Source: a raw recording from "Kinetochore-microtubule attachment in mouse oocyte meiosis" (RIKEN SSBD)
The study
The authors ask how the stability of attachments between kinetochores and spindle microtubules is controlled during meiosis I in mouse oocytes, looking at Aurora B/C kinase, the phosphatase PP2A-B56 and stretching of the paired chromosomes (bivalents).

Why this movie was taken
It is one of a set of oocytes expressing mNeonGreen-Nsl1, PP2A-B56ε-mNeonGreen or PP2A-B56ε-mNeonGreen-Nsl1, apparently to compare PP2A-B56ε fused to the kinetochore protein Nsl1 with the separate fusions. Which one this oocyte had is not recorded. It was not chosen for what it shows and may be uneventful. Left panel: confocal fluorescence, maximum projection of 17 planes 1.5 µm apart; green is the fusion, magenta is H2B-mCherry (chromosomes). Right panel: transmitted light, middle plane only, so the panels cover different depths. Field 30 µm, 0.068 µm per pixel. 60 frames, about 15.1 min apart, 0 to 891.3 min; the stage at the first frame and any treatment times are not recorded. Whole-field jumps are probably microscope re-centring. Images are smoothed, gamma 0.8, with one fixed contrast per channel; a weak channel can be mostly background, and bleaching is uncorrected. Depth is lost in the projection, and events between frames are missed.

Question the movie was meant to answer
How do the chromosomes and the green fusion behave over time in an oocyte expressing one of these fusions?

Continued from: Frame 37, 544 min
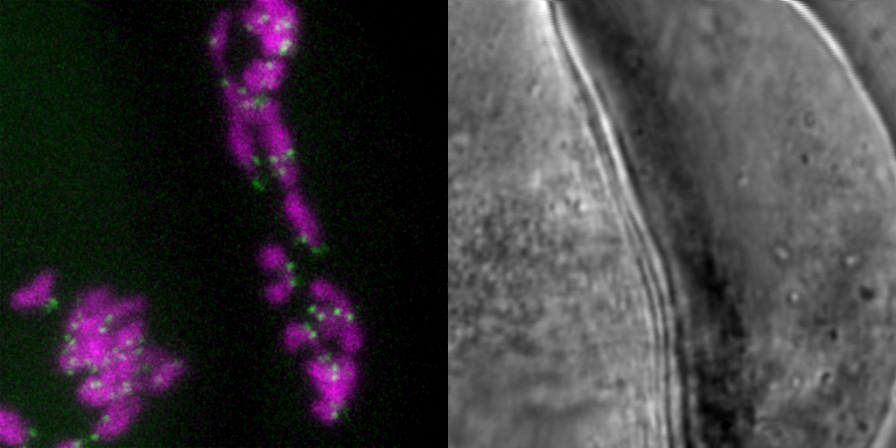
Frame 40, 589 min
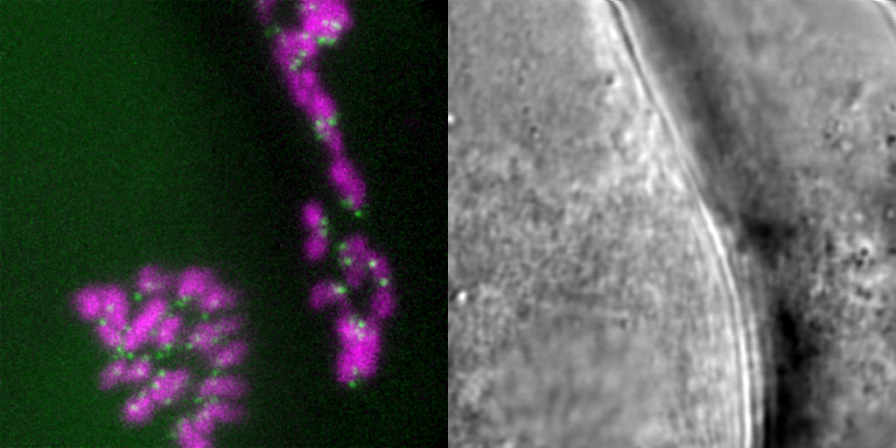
The ooplasm is building its second meiotic spindle, and the retained chromosomes appear to be entering prometaphase II. Their compact clump loosens at 559 min while outliers still carry kinetochores facing it. By 589 min the upper outlier has joined an open array about 12 µm wide that runs beyond the field. Chromosomes near the division boundary lie almost parallel, with many of the fusion's dots on inward sides and arms outward. In transmitted light a smooth, faintly streaked, granule-poor area surrounds them, clearest at 574 min, so unlabelled microtubules are probably spreading and orienting them. No sister separation or tight metaphase plate is visible.

The ooplasm's edge bulges toward the polar body chromosomes, narrowing the gap beside their lower cluster from about 5–6 to 2 µm; local cortical deformation, movement of that set or a change of viewing angle could contribute. The polar body loop has closed into a near single-file strand, but its lower cluster barely changes. Diffuse fusion looks stronger in the ooplasm at 559–574 min as more cytoplasm enters the field. The further jump at 589 min coincides with brightening of H2B and transmitted light, so it is no evidence of new protein.

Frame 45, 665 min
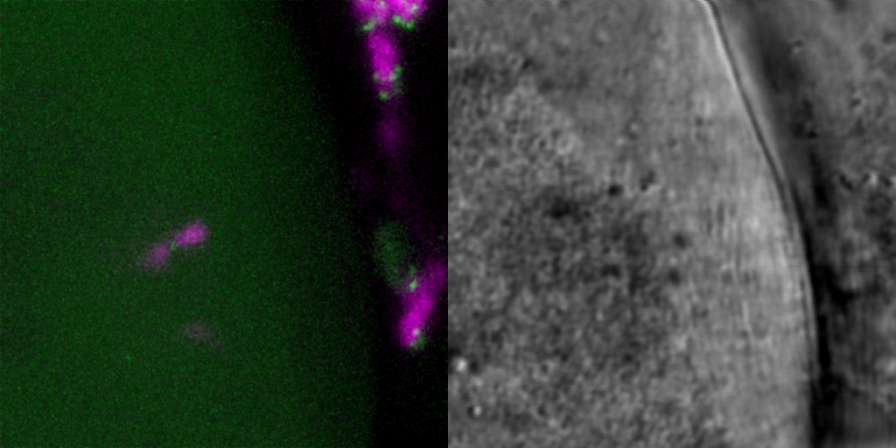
The ooplasm's chromosomes continue through prometaphase II, then most drop out of the imaged depth, so their later state is unknown. By 619–634 min they surround a small hollow centre in an array about 11 × 13 µm, with many of the fusion's dots lining the interior and arms outward. Streaks cross the granule-poor area around them at 634 min, probably second-spindle microtubules. No tight plate or sister separation appears.

By 650 min only a few chromosomes remain visible, and by 665 min mainly one two-lobed body about 4 µm long, with kinetochore signal between its lobes. That fits sister chromatids joined at their centromeres with arms splayed, although two neighbouring chromosomes could look alike. The middle of the polar body strand also fades at 634 min, returns at 650 min and fades again by 665 min, so shifting depth explains these losses better than decondensation. Because the ooplasm set is complete at 634 min but mostly gone at 650 min, when the strand is back, it may also have moved or turned.

The polar body set stays condensed with kinetochore dots. From 634 min an oval patch of diffuse fusion lies beside its lower cluster, partly masked by chromosomes at 650 min; it is possibly a cytoplasmic pocket.

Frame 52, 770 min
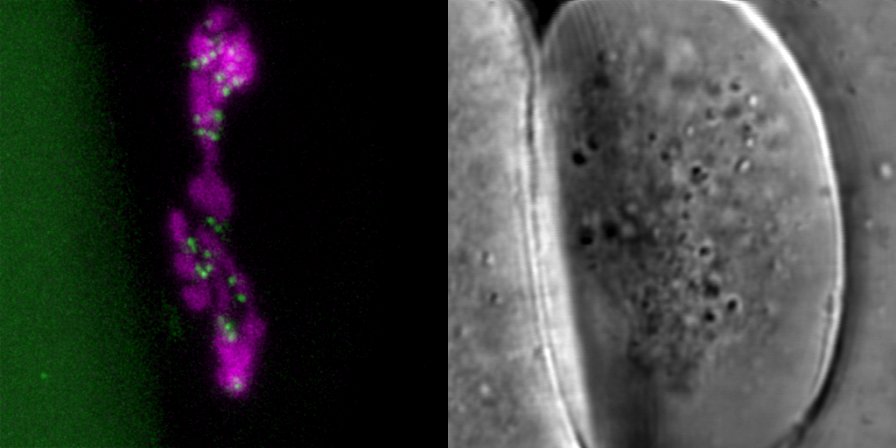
The first polar body now appears to be a separate, probably degenerating cell, holding condensed but nearly static chromosomes. It comes into fuller view as a dome about 20 µm deep and nearly 30 µm tall, with a cleft between its rounded upper end and the oocyte, which strengthens the case for completed cleavage, though abscission still cannot be proven. Its cytoplasm, smooth at 529 min, is now crowded with coarse vesicles.

From 725 min its chromosomes keep almost the same layout, a strand about 26 µm long with dense ends and loose central bodies. Kinetochore dots persist, some paired, without sister separation. Around these sharply focused chromosomes there is almost no diffuse fusion signal, although the same compartment clearly held some at 453–529 min. The polar body has therefore probably lost its unbound fusion by leakage or degradation while its kinetochores keep theirs. The oval patch persists until 755 min and nearly vanishes by 770 min; the transmitted view changes focus at that moment, so the patch may simply have left the imaged depth.

Ooplasm chromosomes briefly reappear at 680 min as several scattered bodies, then leave view, so arrival at metaphase II cannot be judged.

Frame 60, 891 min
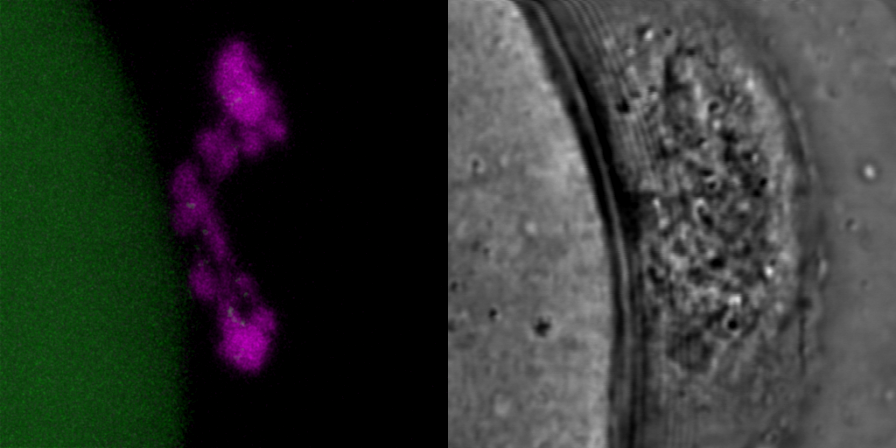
The first polar body appears to die abruptly at the end, while the neighbouring oocyte remains intact. Until 876 min it keeps its smooth, domed outline, but by 891 min this has collapsed into a coarsely granular remnant, from about 20 to 11 µm deep. Membrane rupture with loss of contents probably explains this, as expected if the cell was already degenerating. The oocyte's flattened border bulges into the space, as expected when a turgid neighbour stops pressing on it.

Before that, the polar body's chromosome strand shortens gradually from about 26 to 22 µm and kinks from 846 min, through residual movement or turning. The fusion's dots dim by about a third between 801 and 876 min, then almost vanish at 891 min. H2B-mCherry loses only about a tenth over the whole period. Kinetochores were therefore probably losing fusion before the collapse, and the sudden final loss suggests disassembly or washout at rupture rather than bleaching, though defocus may contribute.

Only a faint haze remains where the oval patch lay, lingering until about 846 min. The ooplasm retains diffuse fusion, but its chromosomes stay unseen, leaving the outcome of meiosis II unknown.

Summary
The oocyte resumed meiosis at 30–45 min, when its germinal vesicle broke down and chromatin condensed into bivalents. By 106–166 min the bivalents formed a hollow belt with kinetochores mostly facing inward, probably around unlabelled microtubules. From about 196 min opposing pulls stretched many bivalents, with the fusion's dots at opposite tips (242 min). Bi-orientation then persisted while alignment remained unsettled: bivalents drew together, scattered and regrouped by 393 min, suggesting that poleward pulls took hours to balance. One small bivalent looked almost divided by 363 min. Homologues in general separated between 408 and 423 min, about six hours after nuclear envelope breakdown, without a tight plate. Cytokinesis then produced a probable first polar body, leaving chromosome sets on both sides (544 min). The ooplasm's chromosomes re-formed an array resembling prometaphase II by 619–634 min, then left the imaged depth. The polar body's chromosomes stayed condensed without visible sister separation until that cell collapsed, apparently by rupture, by 891 min.

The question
The movie answers the descriptive question clearly through meiosis I, but only partly thereafter. Chromosomes condense, form a belt, stretch, align imperfectly and separate (0–423 min). The fusion overlaps chromocentres at 0 min, marks stretched bivalents' outer tips at 242 and 393 min, leads homologues at 423 min, and marks both sets at 544 min. Its kinetochore dots roughly double in brightness from 121 to about 272 min, without a matching rise in H2B, then level off; another oocyte of the set shows a similar rise. They dip around 438 min, recover on the polar body set by 529 min, and nearly vanish there at 891 min. This early, persistent targeting favours an Nsl1-containing fusion, but B56ε alone is not excluded, and Nsl1 with or without phosphatase would look alike. Without construct identity, matched controls or microtubule labelling, it does not answer whether tethered phosphatase stabilises attachments.

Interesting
1. A small bivalent appeared at 363 min as two faint halves with kinetochore dots only at their far ends, about 6 µm apart, and the outer half lay alone at 393–408 min, before general anaphase. It could be a prematurely separated bivalent; confidence is moderate, since a thin link may remain. Such separation precedes most meiosis I errors in aged mouse oocytes (PMC4507009). Faster three-dimensional kinetochore tracking, with chromosome counts and cohesin staining, would test this.

2. The polar body first held diffuse fusion, at least as bright at 438 min as in the adjoining ooplasm, but almost none by 770 min, while its kinetochores kept their dots. Its cytoplasm had become vesicular, and the dots faded before the collapse at 891 min. Early membrane leakage or protein degradation in a dying cell could explain this; the loss is fairly certain, its cause is not. An inert fluorescent protein with a membrane-integrity dye would separate these ideas. Its size, about 20 × 30 µm, need not be abnormal.

3. Polar body chromosomes formed a loop with several inward-facing kinetochores (499 min), later closing into a strand. Residual microtubules may organise them, or they may simply spread within an elongated cell. The pattern is fairly clear, its mechanism uncertain. Tubulin imaging and brief nocodazole treatment would test it.

